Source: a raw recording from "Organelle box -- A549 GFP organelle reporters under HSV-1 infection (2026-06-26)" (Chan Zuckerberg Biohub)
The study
Live human A549 lung adenocarcinoma cells, each well carrying one GFP-tagged organelle marker, were left uninfected or given mCherry-tagged herpes simplex virus 1 at MOI 3, and imaged on a spinning-disk confocal every 3 h. The collection allows organelles to be compared with and without infection.

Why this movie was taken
It is one field of the uninfected control (well A2) for the chromatin marker; other fields of this well and of infected wells were filmed the same way. It was not chosen for what it shows and may be uneventful. Top left: GFP-tagged H2BC21 (chromatin), a maximum projection that may not span the cells' whole depth. Top right: label-free phase, one plane. Bottom left: virus mCherry, which would fill infected cells, one plane. Bottom right: Hoechst (DNA), one plane. Seven frames, at 0, 3, 6, 9, 12, 15 and 18 h after virus was added to the infected wells; 0.352 µm per pixel. Contrast is fixed, with gamma 0.7 on fluorescence; the brightest parts can saturate. Bleaching, drift and focus are uncorrected. Cells can move, divide or detach unseen between frames.

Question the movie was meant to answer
Without virus, what do the nuclei, chromatin marker, cell shape and cell number do over 18 h, and is there any signal in the mCherry channel?

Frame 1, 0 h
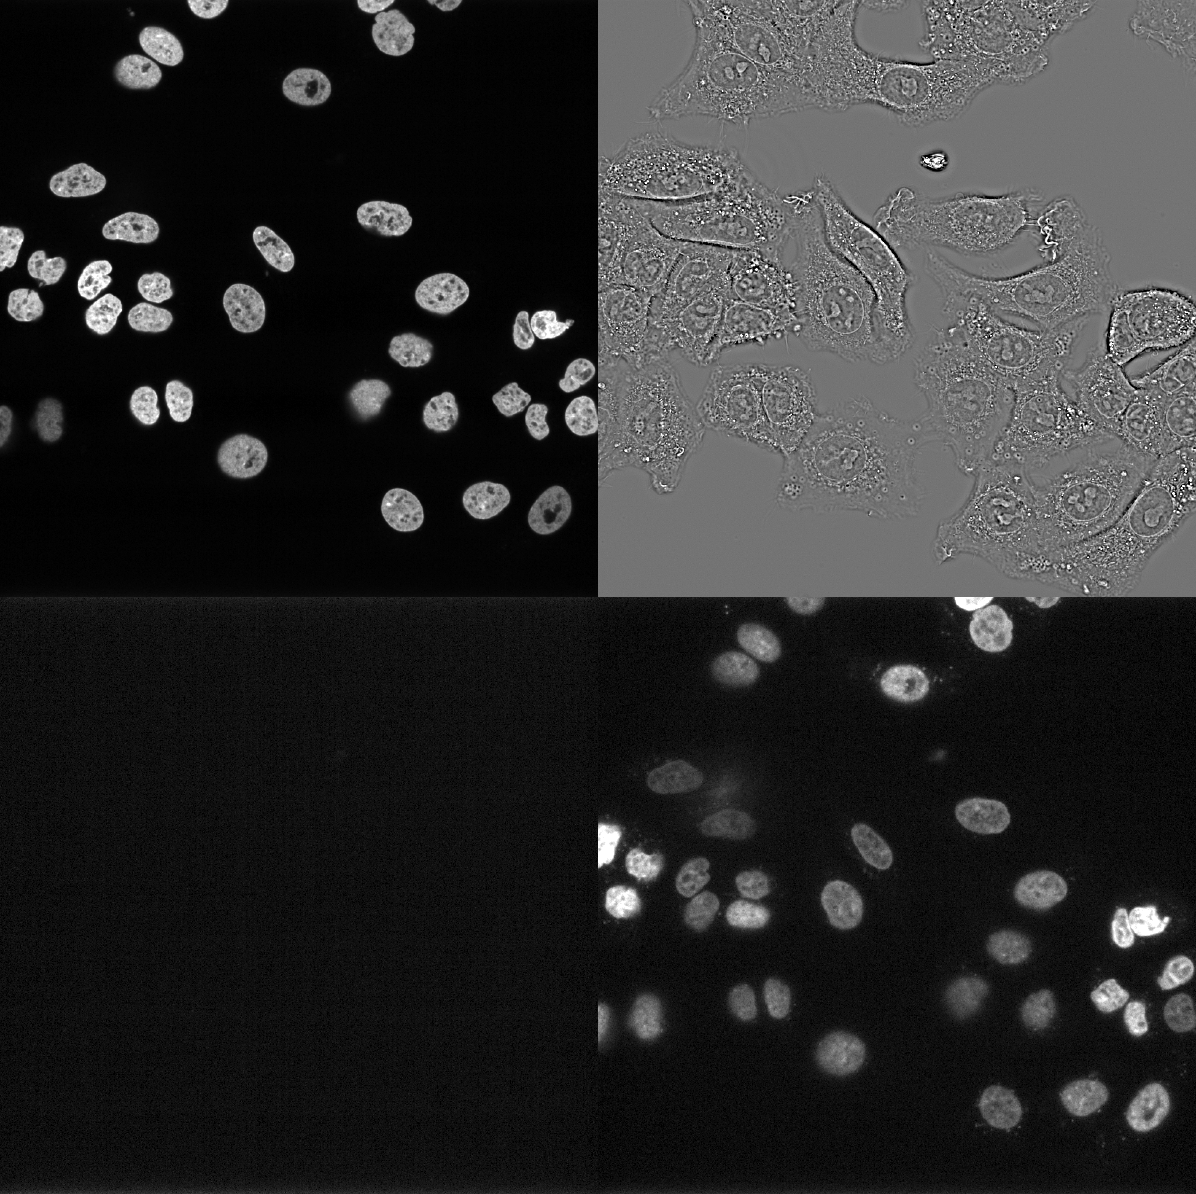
These A549 cells are a lung-derived epithelial cancer line growing as a subconfluent sheet, and nearly every nucleus carries GFP-tagged H2BC21, a core histone built into nucleosomes, so the marker reports where chromatin lies and how tightly it is packed. In infected wells, HSV-1 would replicate inside nuclei, where it is known to push host chromatin toward the nuclear rim (PMC6832731). This well gets no virus, so it shows what growth, migration, division and repeated imaging do by themselves.

The cells are now adherent and in interphase. They lie flat in islands with open substrate between them, leaving room to spread and divide. H2BC21 fills about 37 nuclei, counting those cut by the field edge, with a fine-grained texture broken by dark holes; the larger ones match the nucleoli seen in phase, where chromatin is sparse. Hoechst marks the same nuclei, though its brightness varies more between cells, probably from uneven dye uptake, DNA content and focus. No condensed mitotic chromosomes are evident. Close pairs of small nuclei may be recent sisters, but crowding could also explain them. Several nuclei are notched or lobed, and one near the right-hand cluster has a pointed extension, so irregular shape exists here without virus. The mCherry channel shows only background, as expected.

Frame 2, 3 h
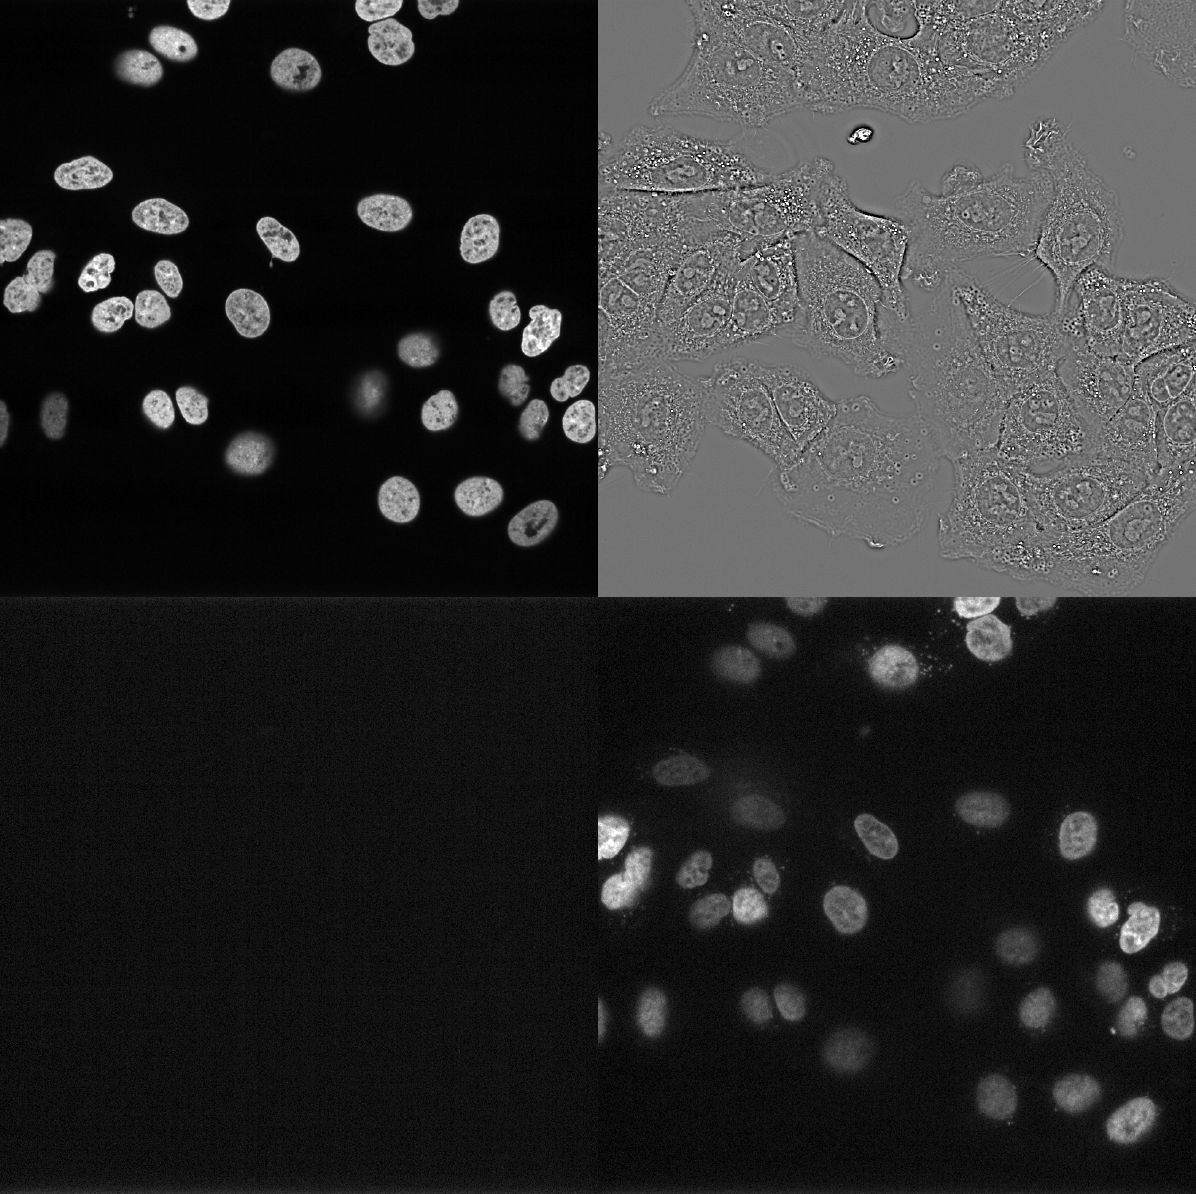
The cells spent these three hours spreading and migrating, not dividing: the nuclei are about as many as before, and none shows condensed chromosomes. The upper island has closed most of its bay. The large flat cell at the lower centre has widened its thin lamella over bare substrate, with a small ruffle at its edge, probably from actin-driven protrusion. A cell by the right-hand gap has reoriented and moved, carrying its nucleus along.

Nuclear shape changes with this movement. A compact, bright-edged cell in the right-hand cluster has flattened against its neighbours, and its pointed nucleus is now lobed without the extension, so that point was a reversible distortion, probably from cytoskeletal pulling or crowding. One elongated nucleus shows a thin H2BC21 stalk ending in a knob, near where a faint speck lay at 0 h; this could be a chromatin herniation or a tethered micronucleus.

Softer chromatin texture in several nuclei probably reflects focus. mCherry stays at background.

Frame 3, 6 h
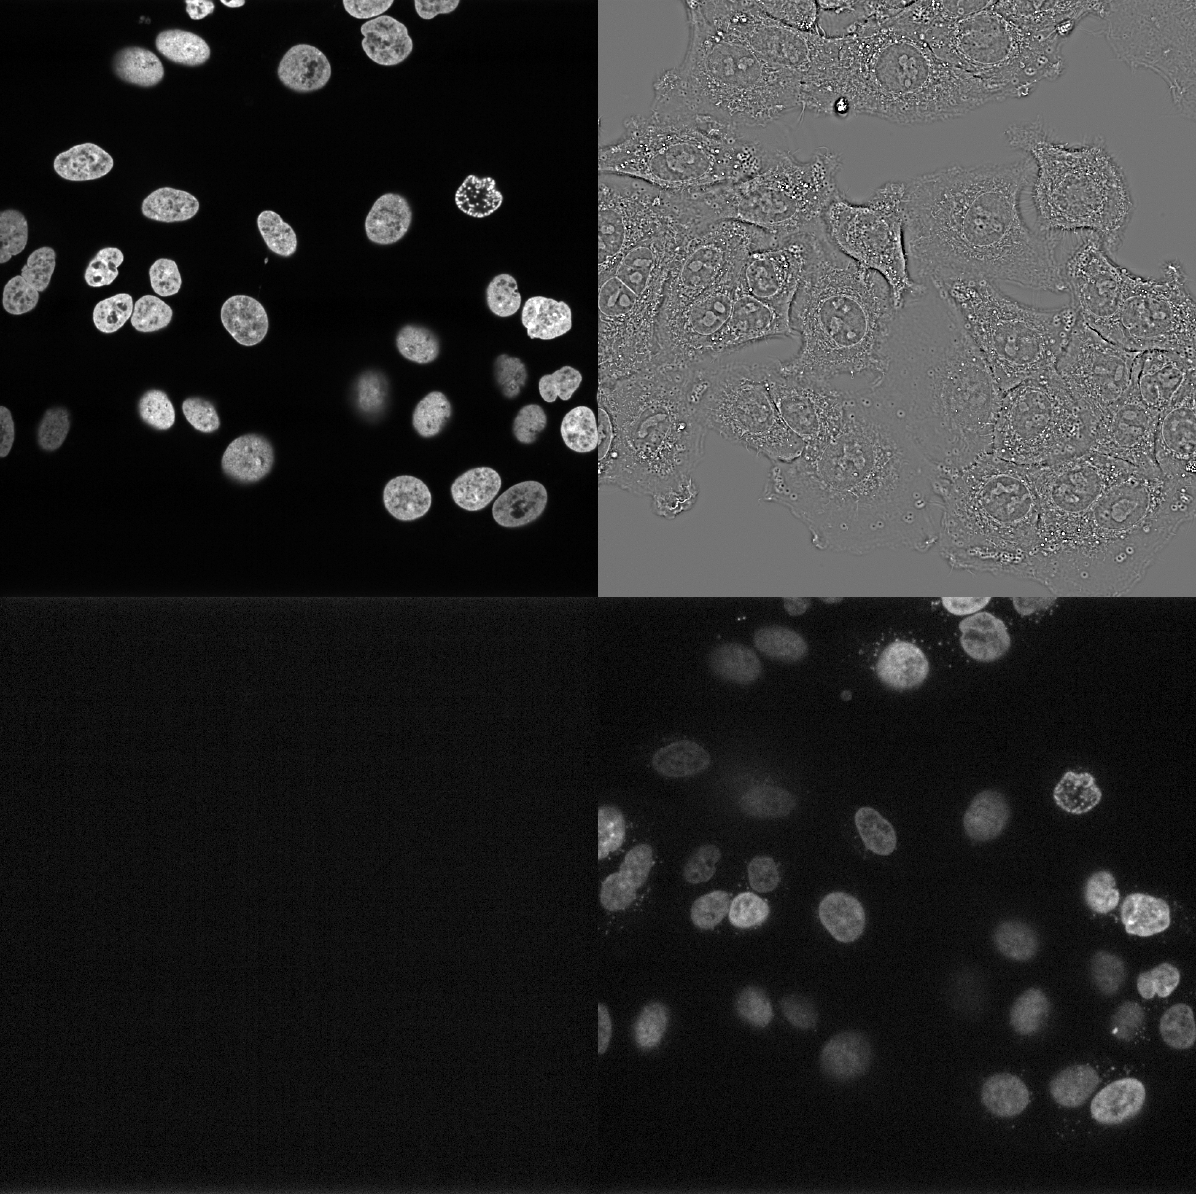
One cell at the upper edge of the right-hand cluster is probably entering mitosis, the first condensed nucleus in this field. Its H2BC21, evenly textured at 3 h, has condensed into bright clumps along the nuclear rim and scattered through a dark interior, and Hoechst shows the same pattern, so the DNA itself has compacted. This fits prophase, when condensin folds chromosomes, many still held at the nuclear envelope. The rim still looks intact, with an indentation that could mark centrosomes and microtubules pressing on it. The cell has pulled in its long tail and become compact but not yet round. Early apoptosis is possible, though there is no blebbing. Another division has probably already finished at the upper margin, where a smooth nucleus has given way to a small, crinkled one with a second beside it, although the field edge cuts both.

Elsewhere, migration continues: the neighbour has spread into the vacated gap and its nucleus has turned. The formerly pointed nucleus is rounder. The H2BC21 knob now sits just off its elongated nucleus, and a very faint H2BC21 thread reaches toward it from the next nucleus below. The knob and thread could be remnants of a chromatin bridge between sister nuclei, though no continuous link is seen. mCherry remains at background.

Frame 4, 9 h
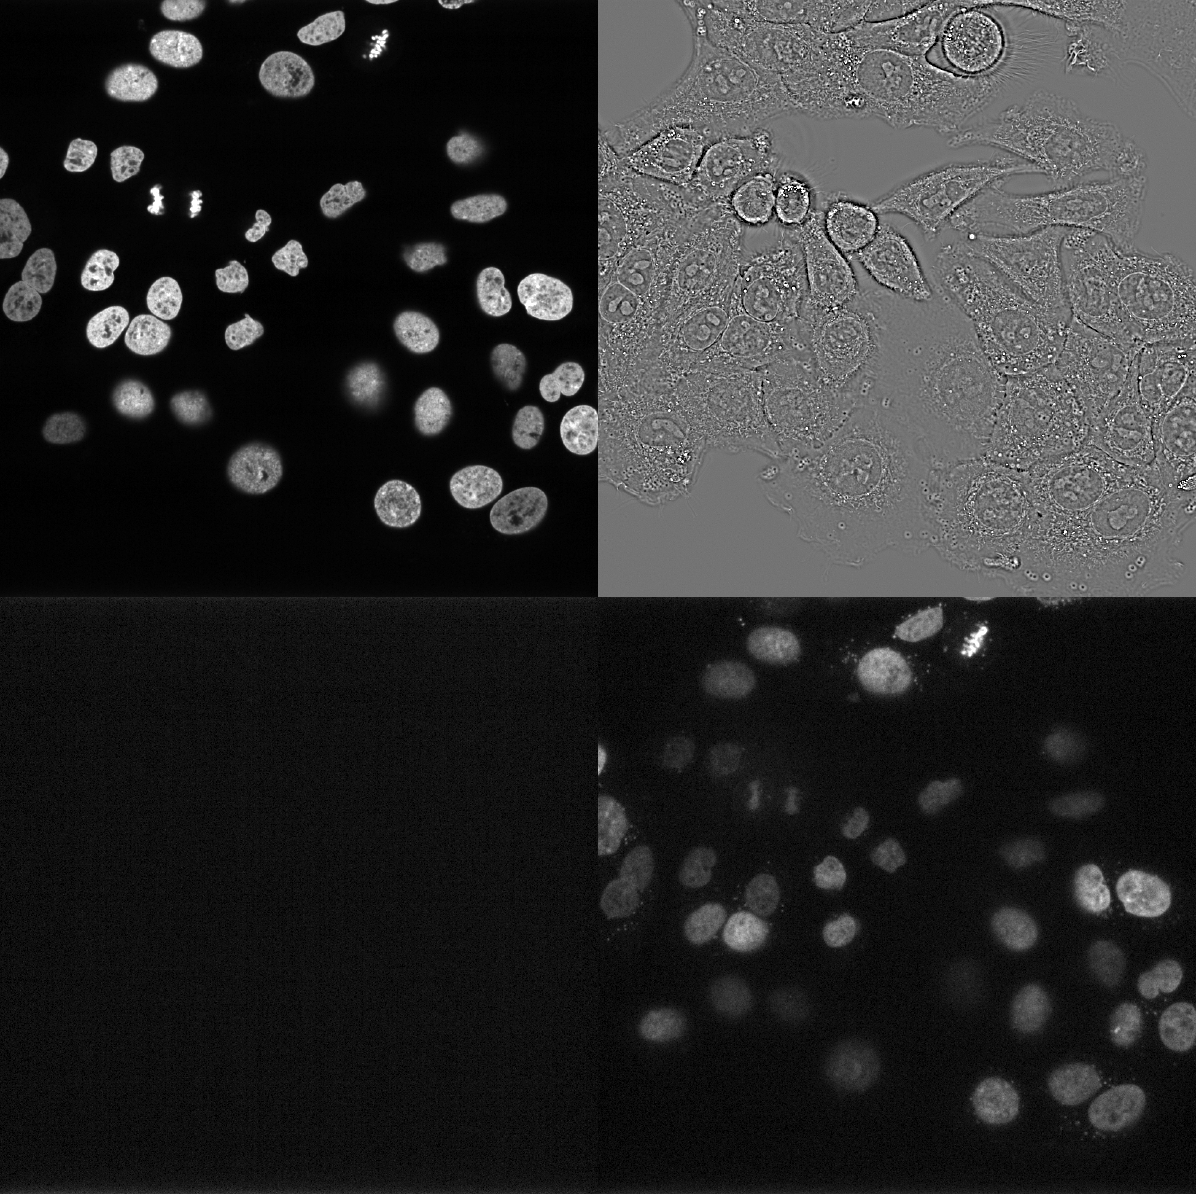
The field has entered a burst of division. Near the upper edge, a cell has rounded up, holding the substrate by fine retraction fibres while its chromosomes form a compact metaphase plate. In the central group, the cell above the cluster is in late anaphase or telophase: two parallel H2BC21 and Hoechst masses lie in two rounded, apparently cleaving cell bodies, so spindle segregation and actomyosin furrowing are nearly complete.

At least three nearby nuclei have been replaced by pairs of smaller, crinkled ones, some in still-rounded cells. These are probably daughters in early G1, re-expanding their chromatin inside new envelopes. A pair also occupies the 6 h prophase cell's site, favouring mitosis over apoptosis there. The large flat nucleus beside it probably divided too, but migration makes that lineage less certain.

The clustering suggests partial synchrony, perhaps from plating, and shows that Hoechst and imaging do not block mitosis here. mCherry remains at background.

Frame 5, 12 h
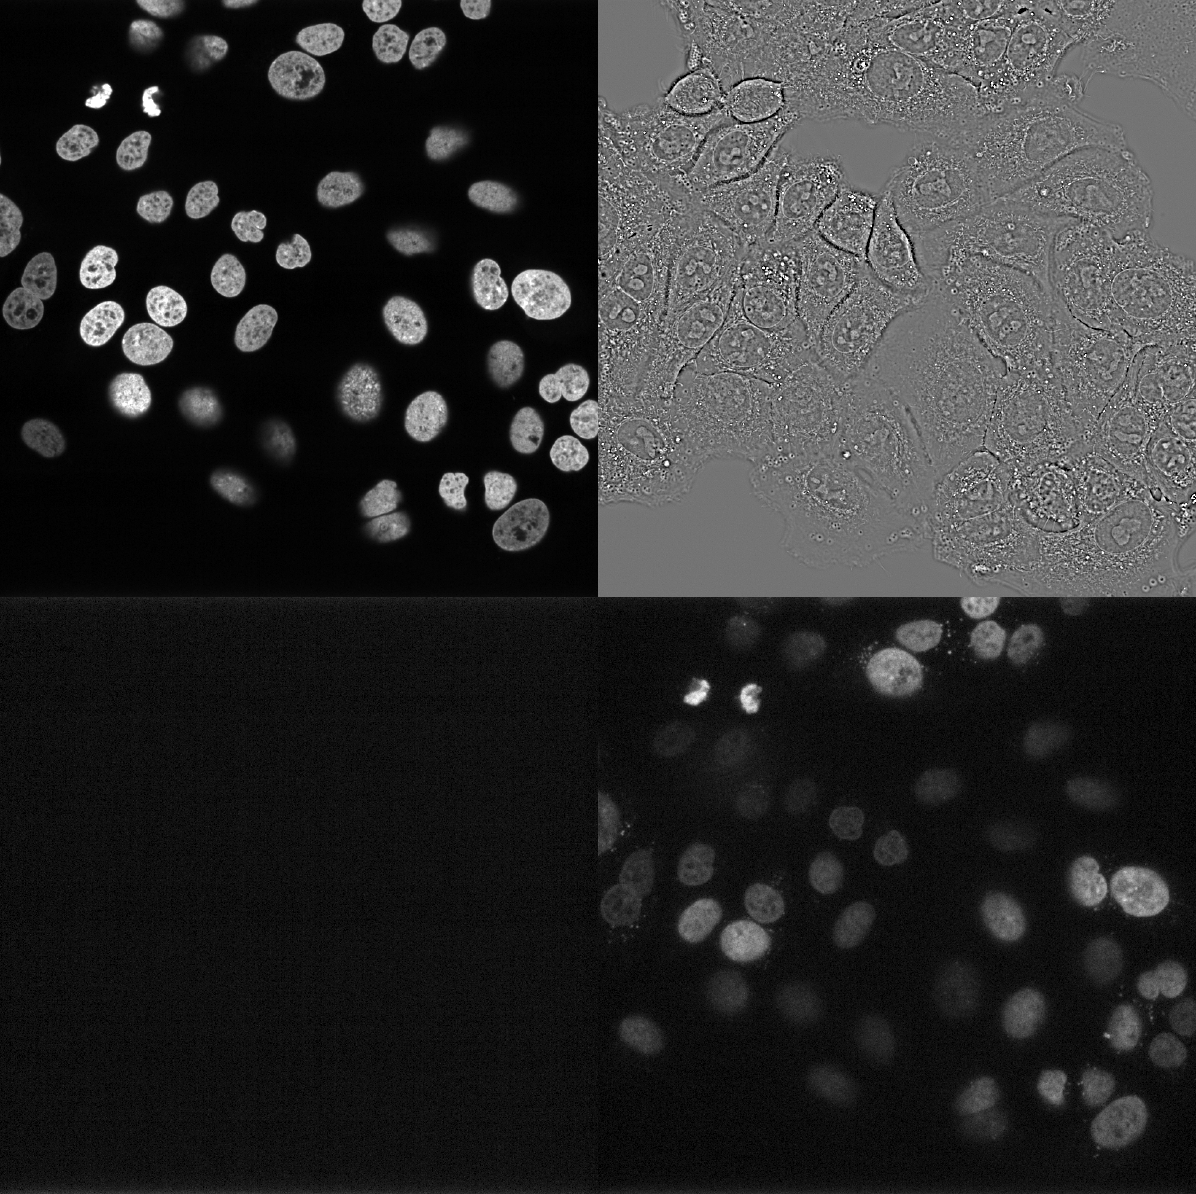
The division wave continues, and the 9 h mitoses have completed. The metaphase cell near the upper edge has given way to two flattened cells with oval nuclei, and the anaphase pair has become two interphase-like nuclei, so decondensation and respreading fit within three hours. Some crinkled nuclei seen at 9 h are now smooth ovals, but the pair beside the gap remains small and deeply notched in cells still partly rounded, suggesting that nuclear re-expansion varies.

New sister pairs probably replace the large flat cell's nucleus, two nuclei in the lower-right cluster and one at the right edge. One of these parents had granular chromatin at 9 h, probably early condensation. At upper left, both nuclei of the neighbouring pair seen at 9 h have probably entered mitosis: one cell is in telophase, with two curved, compact H2BC21 and Hoechst masses in separate bodies, and the other nucleus has been replaced by two smaller ones.

Nuclear number has risen from about 45 to 51, roughly 15% in three hours, mainly through division, and spreading cells are narrowing the upper gap. No death is evident, and mCherry remains at background.

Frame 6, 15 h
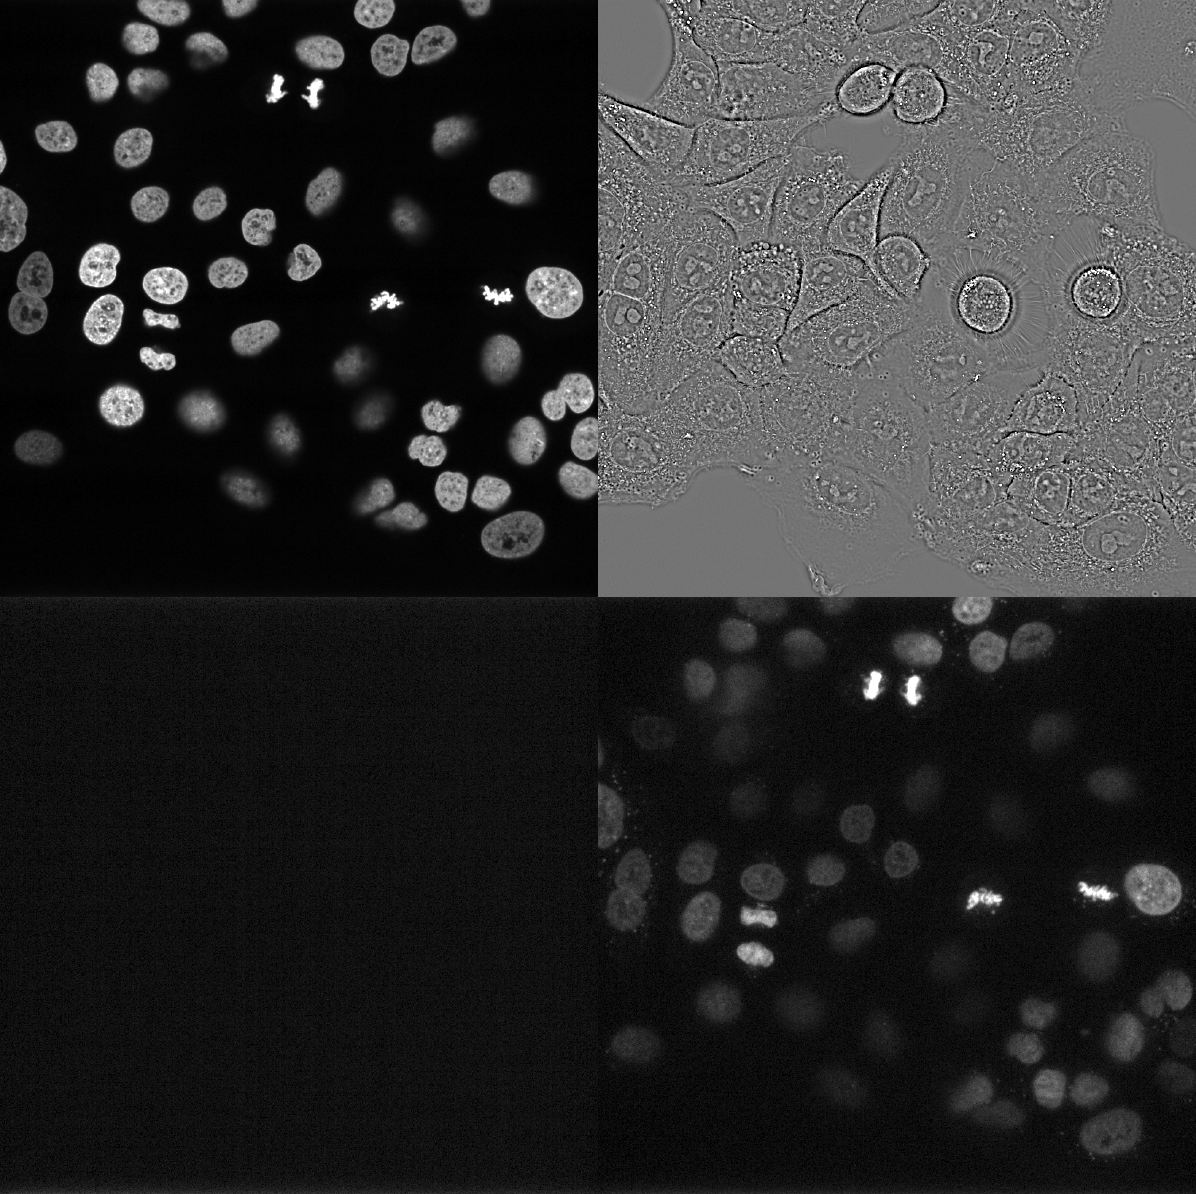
The division wave is still running, with at least six nuclei from 12 h now in mitosis or replaced by pairs. The notched nucleus beside the large bright one has become a ragged chromosome plate, as has a nucleus to its left. Both cells are in late prometaphase or metaphase, rounded and trailing radial retraction fibres, so that notch did not block mitotic entry.

By the upper gap, a large nucleus has given way to two compact H2BC21 masses in two rounded bodies, in late anaphase or telophase. A central-group pair is slightly later, its chromatin still dense. Two notched daughters and a dimmer pair probably replace two lower nuclei. One was granular at 12 h, while another granular nucleus, below the left-central group, is still granular and undivided, so granular texture does not mean that mitosis follows within three hours.

The upper-left telophase daughters have flattened and decondensed, while the older pair beside the gap remains notched after six hours. No death is evident, and mCherry stays at background.

